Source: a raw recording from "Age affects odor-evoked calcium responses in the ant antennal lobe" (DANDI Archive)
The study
The authors image calcium in the antennal lobe of living clonal raider ants (Ooceraea biroi) and ask whether odour coding differs between young, nurse-like ants (about two weeks old) and older, forager-like ants (about two months old). Ants receive five general odorants, two alarm pheromones or paraffin oil solvent; odours are at 3% or 48%.

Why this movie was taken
It is one trial of many, not chosen for what it shows. A 15-day-old worker receives 3% 4-methyl-3-heptanol, an alarm pheromone, triggered from 2.4 to 7.4 s. GCaMP6s reports calcium in Orco-positive olfactory sensory axons in glomeruli of the right antennal lobe (up lateral, right anterior; the picture may be rotated or mirrored). Top row: mean of 4 planes 25-70 µm deep; bottom: 4 planes 85-130 µm deep, with separate contrast. Left: fluorescence; right: dF/F against the first 3 volumes (dark grey none, brighter a rise, black a fall). Forty volumes, 1.21 s apart, 0 to 47.18 s; 0.385 µm per pixel. Only 8 of 33 planes are used, so glomeruli elsewhere are missed. Planes are aligned in x and y only; depth shifts can cause flicker or mottling, and bleaching is uncorrected.

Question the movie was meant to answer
Does calcium in the imaged glomeruli change around the odour period, and if so where, when and for how long?

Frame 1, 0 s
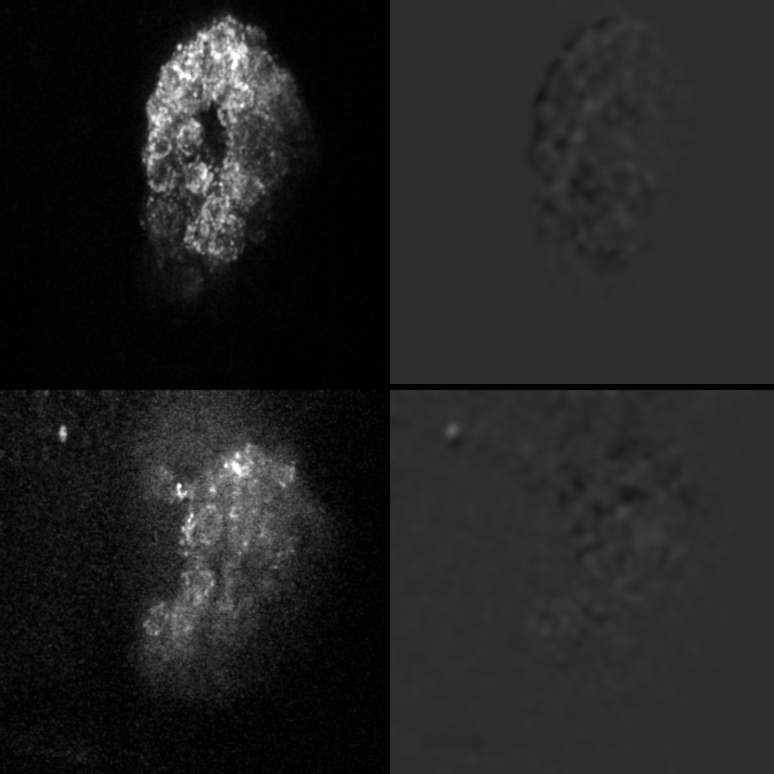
The olfactory sensory axons of this young worker are at rest, sampled before the alarm pheromone is triggered. Each axon comes from an antennal neuron whose odorant receptor works with Orco as an odour-gated cation channel. In insects generally, neurons sharing a receptor converge on one glomerulus, where spikes admit calcium into their terminals and drive transmitter release onto projection neurons and local interneurons. GCaMP6s here reports only that sensory input, not the lobe's output. Ants have hundreds of glomeruli, and earlier raider ant work found that alarm pheromones activate only a few, so a sparse response is plausible.

In the shallow planes, GCaMP6s-filled terminals outline closely packed glomeruli, several as rings, suggesting that axons arborise mainly near the glomerular rim. The unlabelled gap among them is probably core neuropil or tracts without Orco axons. Deeper glomeruli look fainter, at least partly because tissue scatters light. This brightness reflects resting calcium together with sensor amount and axon density, so brighter glomeruli need not be more active. The dF/F shows only weak mottling and no glomerulus-shaped rise; since this volume helps define the baseline, that flatness is partly built in. The isolated bright spot lies outside the lobe and is not a glomerular response.

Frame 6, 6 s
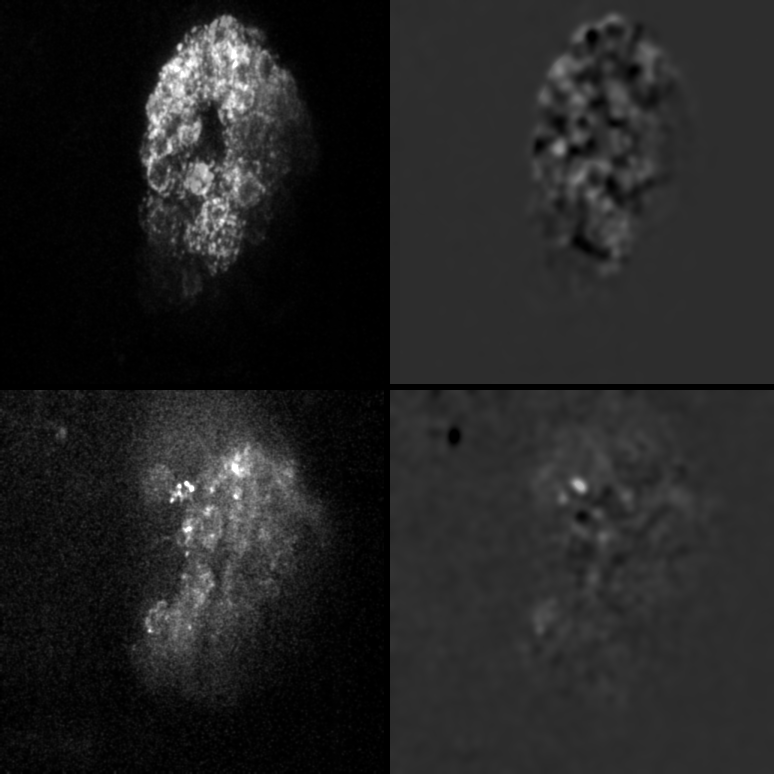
The lobe appears to shift within the imaged depth early in the odour period, so most changes in the sensory axons are not yet separable from movement. From about 4 s to 6 s, the shallow glomeruli develop steadily stronger rises and falls side by side, often within one glomerulus. Their outlines change too: a ring beside the unlabelled gap loses its shape, while the glomerulus below it looks more filled. Calcium entry through one receptor's axons should instead brighten a whole glomerulus. Odour can suppress sensory neurons, but neighbouring rises and falls within one glomerulus favour a depth shift. Muscle or haemolymph movement could displace the brain; whether the odour provoked it is unknown.

In the deep planes, a punctate cluster at the lobe margin brightens, but it and the fading spot outside the lobe were already changing in the baseline volumes, before odour could act, so both probably report movement. A rim-labelled glomerulus farther along rises weakly. A very dim glomerulus at the medial end of the deep lobe is about a quarter above baseline at 6 s. That could be the first calcium entry driven by the pheromone, although one volume cannot establish it.

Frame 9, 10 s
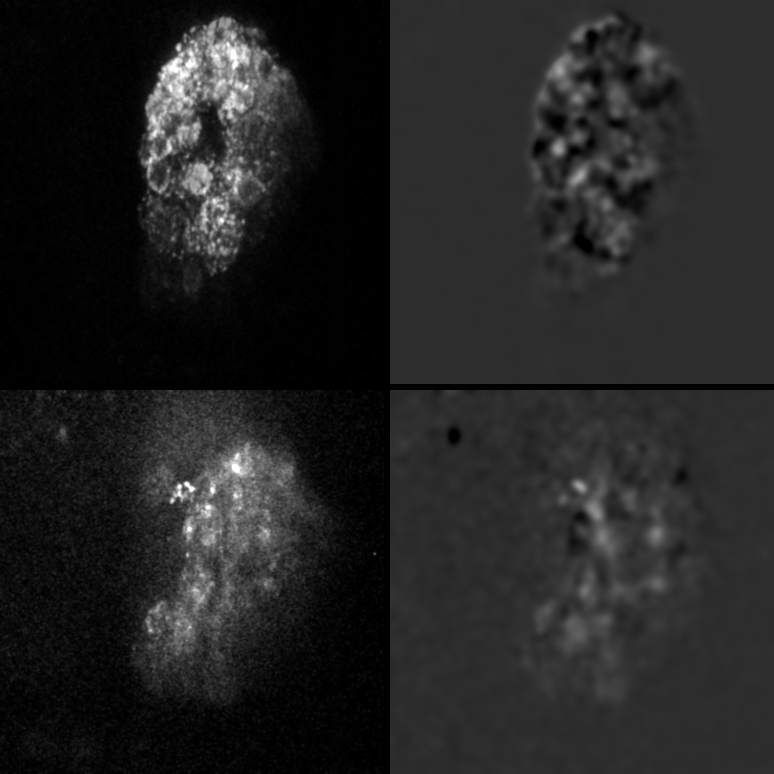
The pheromone now probably drives calcium into the axons of at least one deep glomerulus, while movement of the lobe still explains the shallow changes. A dim, compact glomerulus about 12 µm across at the medial end of the deep lobe brightens as a whole, from about a quarter above baseline at 6 s to a half at 7 s and three quarters by 10 s. Its rise starts inside the odour period and continues at 7 s, when the shallow mottling eases, so it does not follow the displacement. Tissue beside it rises much less. In a second pheromone trial from this ant the same spot brightens at the same time, whereas in a propionic acid trial it dims.

A second compact patch, next to the rim-labelled glomerulus, rises by about a fifth to a quarter at 8-10 s; it too brightens in the other pheromone trial. Signals along the inner strip and on the far side also grow, but new puncta appear there and the faint glomerulus beside the punctate cluster fades, as expected if different axon tissue entered the planes. The cluster itself dims and returns with the mottling, which suits movement. None of the bright shallow glomeruli brightens as a whole.

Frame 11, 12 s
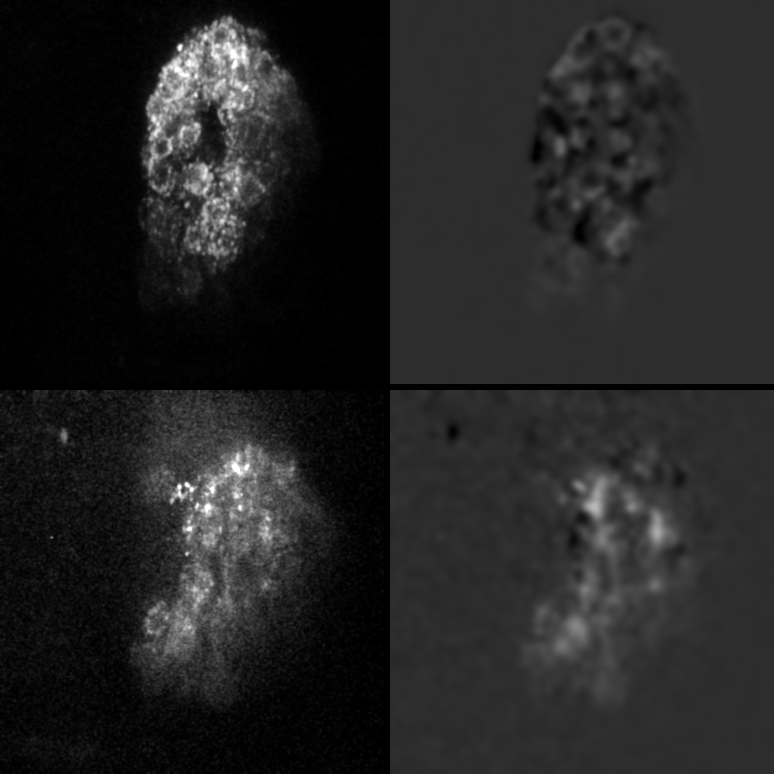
Calcium in the deep pheromone-responsive axons reaches its highest level while the lobe settles partly back toward its starting depth, so displacement cannot explain the rise. By 12 s the shallow mottling has weakened, the ring beside the unlabelled gap is clear again and the spot outside the lobe partly recovers. The return is incomplete, because the lobe's margin beside those rings stays dark. Over the same seconds the medial glomerulus climbs to about 80% above baseline and the compact patch next to the rim-labelled glomerulus nearly doubles its rise, to about 45%. Summed over the deep lobe, fluorescence is about 18% above baseline, a net gain rather than an exchange of rises and falls.

The strip beside the punctate cluster and a patch on the far side strengthen too, by roughly 60-70% locally, although the cluster does not grow. A maximum nearly 5 s after the trigger ended is not too late for odour drive: in another raider ant given concentrated isopropanol in this setup, lobe-wide calcium also peaks near 11 s, as expected if odour delivery, clearance and GCaMP6s are slow. The streaky strip and far-side patch fit no clear glomerulus and may still mix calcium with changing tissue. A very dim shallow patch at the medial margin also rises by about half, perhaps from scattered light or a neighbouring glomerulus.

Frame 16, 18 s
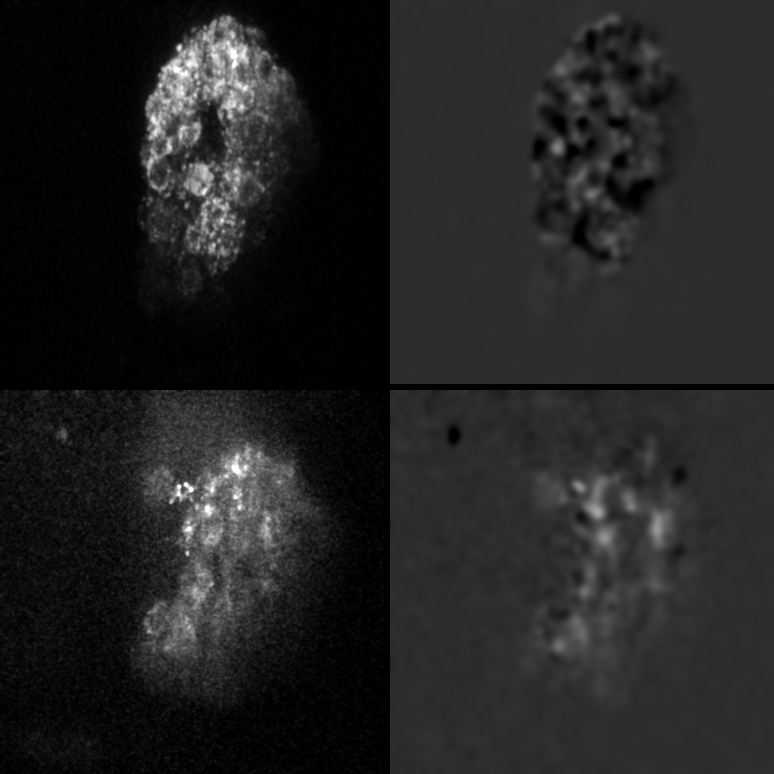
The deep response passes its peak and starts a slow decline, while the lobe stays displaced. The return at 12 s was brief: by 13 s the shallow rises and falls are strong again, then ease a little and hold through 18 s, when the ring beside the unlabelled gap is less distinct and the glomerulus below it looks filled. The spot outside the lobe is dim again, and none of the bright shallow glomeruli brightens as a whole.

The deep lobe's net rise is greatest at 12-13 s and then wanes unevenly. The medial glomerulus falls from roughly double its baseline at 13 s to about 45% above it at 18 s, as calcium is cleared from its terminals or drive from the antenna wanes. The patch beside the rim-labelled glomerulus and the far-side patch also decline, the latter from about 70% to 55%. Such slow decay is normal in this preparation: the isopropanol response in another ant is still about two thirds of its maximum at 18 s. Movement still contributes, since the rim-labelled glomerulus loses its ring outline and the faint one beside the punctate cluster reappears.

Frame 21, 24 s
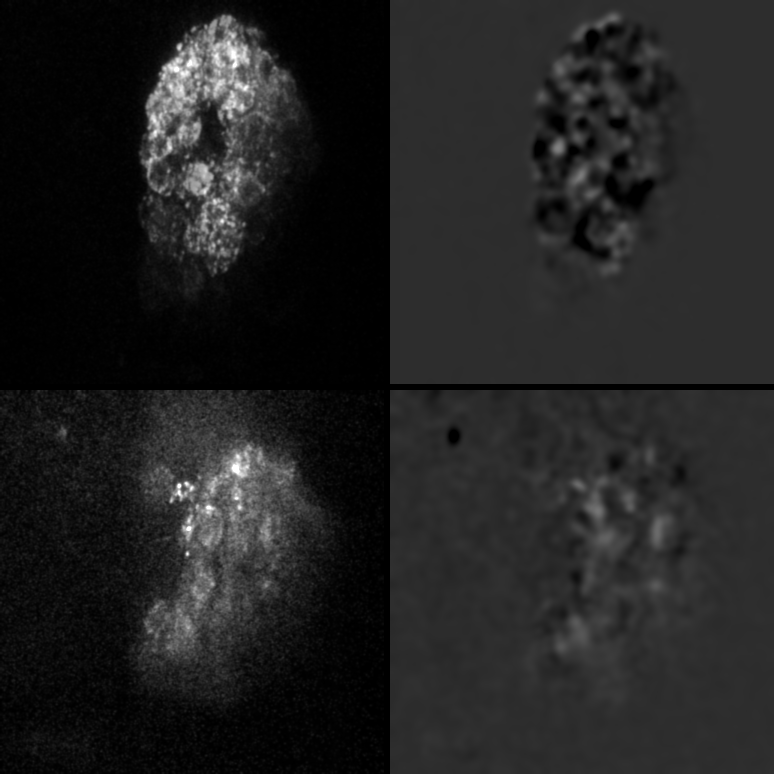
The deep sensory axons now lose much of their calcium signal while the lobe stays displaced, so deep and shallow tissue part ways. From 18 to 24 s the medial glomerulus falls from about 45% to a third above baseline, and the inner strip, the far-side patch and the tissue beside the rim-labelled glomerulus fade with it, unevenly but mostly in place. Remnants last more than 16 s after the trigger ended.

Fading in place over many seconds suits calcium returning toward rest after a long odour response; lingering odour and continued firing probably stretch it beyond GCaMP6s's own kinetics. In ant projection neurons, too, some odour responses outlast a brief stimulus by seconds (PMC2841603). The shallow tissue behaves differently: its rises and falls strengthen after about 21 s, the spot outside the lobe recovers only briefly at 19 s, and the deep punctate cluster flares and dims between volumes, all as expected from movement. Bleaching may add to the fading. Still, none of the bright shallow glomeruli brightens as a whole.

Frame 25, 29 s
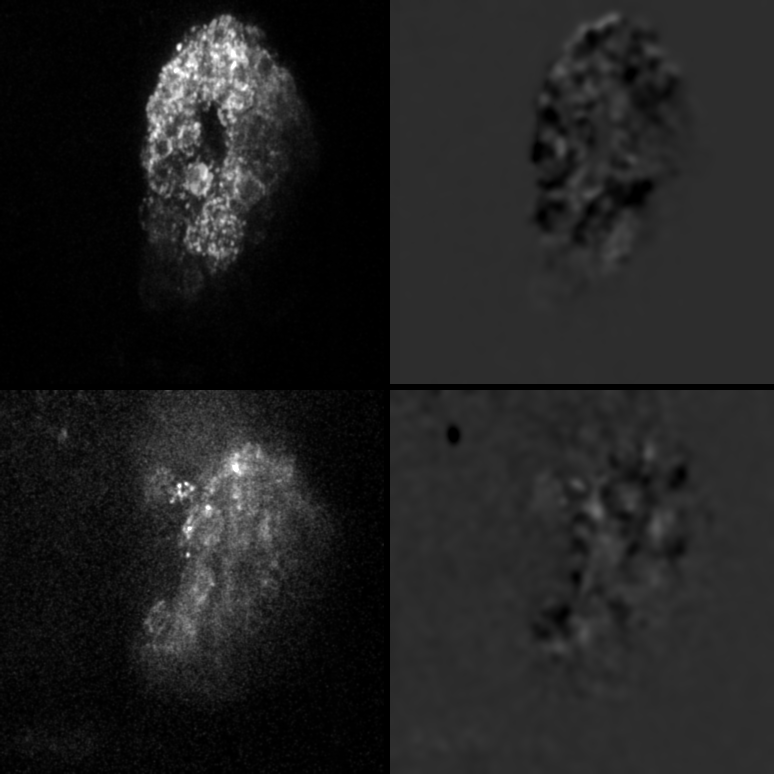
The medial glomerulus returns to about its resting calcium level by 28-29 s, some 20 s after the trigger ended, so the pheromone response there is largely over. Its decline runs on through volumes when the lobe is strongly displaced, and it shows no step when the lobe moves back. That return is abrupt: the shallow rises and falls stay strong through 28 s and then weaken together within one volume. By 29 s the ring beside the unlabelled gap is distinct again and the glomerulus below it looks less filled. So quick and joint a reversal suits tissue displacement better than calcium clearing from many different receptor axons. The return is partial: the lobe margin and the spot outside stay dark.

The rim-labelled glomerulus behaves differently from the medial one. It drops below baseline mostly in a single volume, between 27 and 28 s, as its ring outline re-emerges. Inhibition or bleaching could carry fluorescence below its starting level, but the sudden drop with a changed outline favours different tissue in the planes. Weak remnants persist in the inner strip and far-side patch, consistent with the slow tail of a response, with movement mixed in.

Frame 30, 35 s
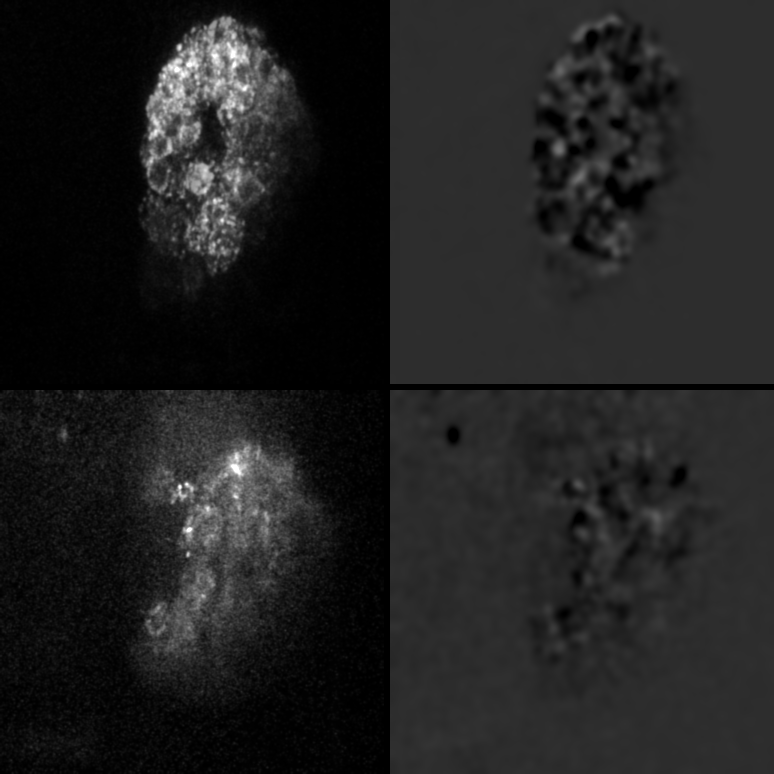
The lobe keeps moving in depth rather than settling, and no sensory axons show a new glomerulus-wide calcium rise. The partial return at 29 s was short-lived: shallow rises and falls strengthen a little at 30 s, ease at 31-33 s and are clearly stronger again by 35 s. By then a glomerulus at the lobe margin has a clearer ring outline and the one below the unlabelled gap looks more evenly filled. Axons of different receptor types are unlikely to change together this long after odour, so renewed displacement fits better.

Among the deep axons, the medial glomerulus drifts slightly below its starting level with no second rise. The inner-strip remnant fades and breaks into small rises beside falls, while the far-side patch keeps only a weak core. The rim-labelled glomerulus shifts between rises and falls within its outline, which argues against sustained inhibition there. Bleaching probably contributes to the slow fading, since the deep planes of this ant also dim steadily with propionic acid, but it would not explain these reversals.

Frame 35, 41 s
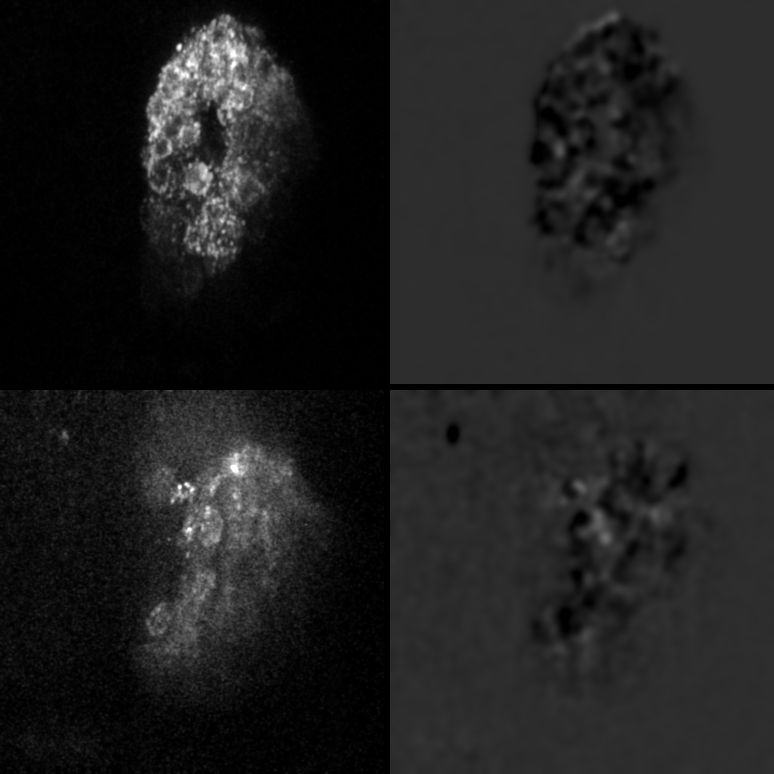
The lobe still wavers in depth, and the sensory axons show no new response that can be assigned to the pheromone, now more than 30 s after its trigger ended. The shallow rises and falls ease at 36-38 s, return at 39 s and weaken again by 41 s, when the unlabelled gap and neighbouring rings are clearer and the glomerulus below looks less evenly filled. This is probably another partial return toward the starting depth. Falls now outweigh rises, so bleaching may add to the residual displacement.

In the deep planes, a glomerulus in the inner strip gains a sharper outline at 40-41 s, with a rise along one side and a fall along the other, as expected if different parts of its axon arbor entered the planes. The faint glomerulus beside the punctate cluster also reappears. The rim-labelled glomerulus darkens again; inhibition is not excluded, but its changing outline still favours movement.

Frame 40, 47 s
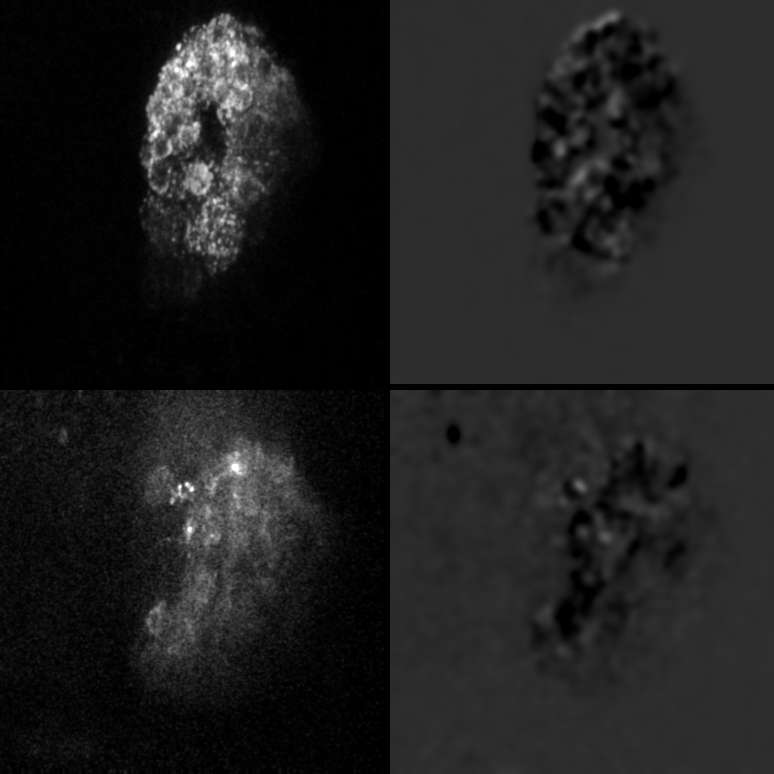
The trial ends with the lobe still moving in depth and no new glomerulus-wide calcium rise in its sensory axons. The return at 41 s was again brief: shallow rises and falls are weakest at 42 s, then strengthen together at 44 s and persist to 47 s, too coordinated across receptor types for a late odour response.

In the deep planes, the punctate cluster's rise vanishes at 44-45 s and reappears by 46 s, while the inner-strip glomerulus loses its sharp outline. Falls deepen along the strip toward the rim-labelled glomerulus, whose ring also blurs, and the far-side remnant nearly disappears. Changing axon tissue with bleaching explains this more simply than inhibition; the deep planes of this ant dim by about a quarter in a propionic acid trial as well.

Overall, the best evidence for a pheromone response is the medial glomerulus in the deep planes, which rose as a whole from about 6 s, peaked at 12-13 s and returned to baseline by about 29 s. The patch beside the rim-labelled glomerulus is a second, weaker candidate. Few responding glomeruli would suit sparse coding of an alarm signal, but others could lie in unsampled planes or be masked by movement.

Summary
Olfactory sensory axons carry odour information into the antennal lobe. In insects generally, axons sharing a receptor converge on one glomerulus, where spikes admit calcium and trigger transmitter release. GCaMP6s reports that input here, not the lobe's output. At 0 s the resting axons outline packed glomeruli, several as rings. From about 4 to 6 s, shallow rises and falls appear side by side while glomerular outlines change, so the lobe probably shifts in depth. These changes ease and return together until 47 s, including brief partial returns at 12, 29 and 42 s. Against that background, a dim deep glomerulus at the medial end of the lobe brightens as a whole from about 6 s, inside the odour period. It reaches roughly 80-100% above baseline at 12-13 s and is back near baseline by about 29 s. A patch beside the rim-labelled glomerulus, the inner strip and a far-side patch rise over similar times, so the deep lobe as a whole gains about 18% at its peak. Deep falls dominate by 47 s, when bleaching probably adds to displacement.

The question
Yes, calcium probably changes, in a few deep glomeruli. The clearest is the medial glomerulus: its rise starts near 6 s, continues when the mottling eases at 7 and 12 s, outlasts the trigger by about 20 s and exceeds that of its neighbours. The same place responds with the same timing in a second 4-methyl-3-heptanol trial from this ant, a corresponding place responds in another ant, and propionic acid gives no rise in this ant. The patch beside the rim-labelled glomerulus also repeats and is a good second candidate. The inner strip and far-side patch are less certain, because changing tissue is mixed with any calcium signal. A late peak does not count against odour drive, since a strong isopropanol response in this setup also peaks near 11 s and decays over tens of seconds. Among the bright shallow glomeruli, mixed rises and falls fit movement better than calcium entry; a very dim shallow patch at the medial margin rises by about half and may be scattered light or a further response. Responses in unsampled planes remain unknown, and no solvent trial was compared.

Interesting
First, the pheromone response appears sparse and sits in glomeruli that are dim at rest. Few dedicated glomeruli would give the alarm signal a distinct input channel. Moderate confidence; full-stack imaging with repeated pheromone and solvent trials would test it.

Second, the response lasts about 20 s beyond the trigger. Odour may linger near the antenna, or the sensory neurons may keep firing. Low confidence in either alone; measuring odour clearance and recording spikes from the antenna would separate them.

Third, the lobe's apparent shift grows early in the odour period. The alarm pheromone might provoke muscle activity or haemolymph movement, but the spot outside the lobe was already fading before the trigger, and coincidence or an airflow effect cannot be excluded. Low confidence; solvent trials with muscle recording and three-dimensional tracking would test it.

Fourth, several glomeruli appear as rings in some volumes and more filled or punctate in others. Sensory terminals may concentrate near the rim, leaving the core to other neurites. Moderate confidence, since optical sections vary; high-resolution stacks with presynaptic and projection-neuron labels would test it.

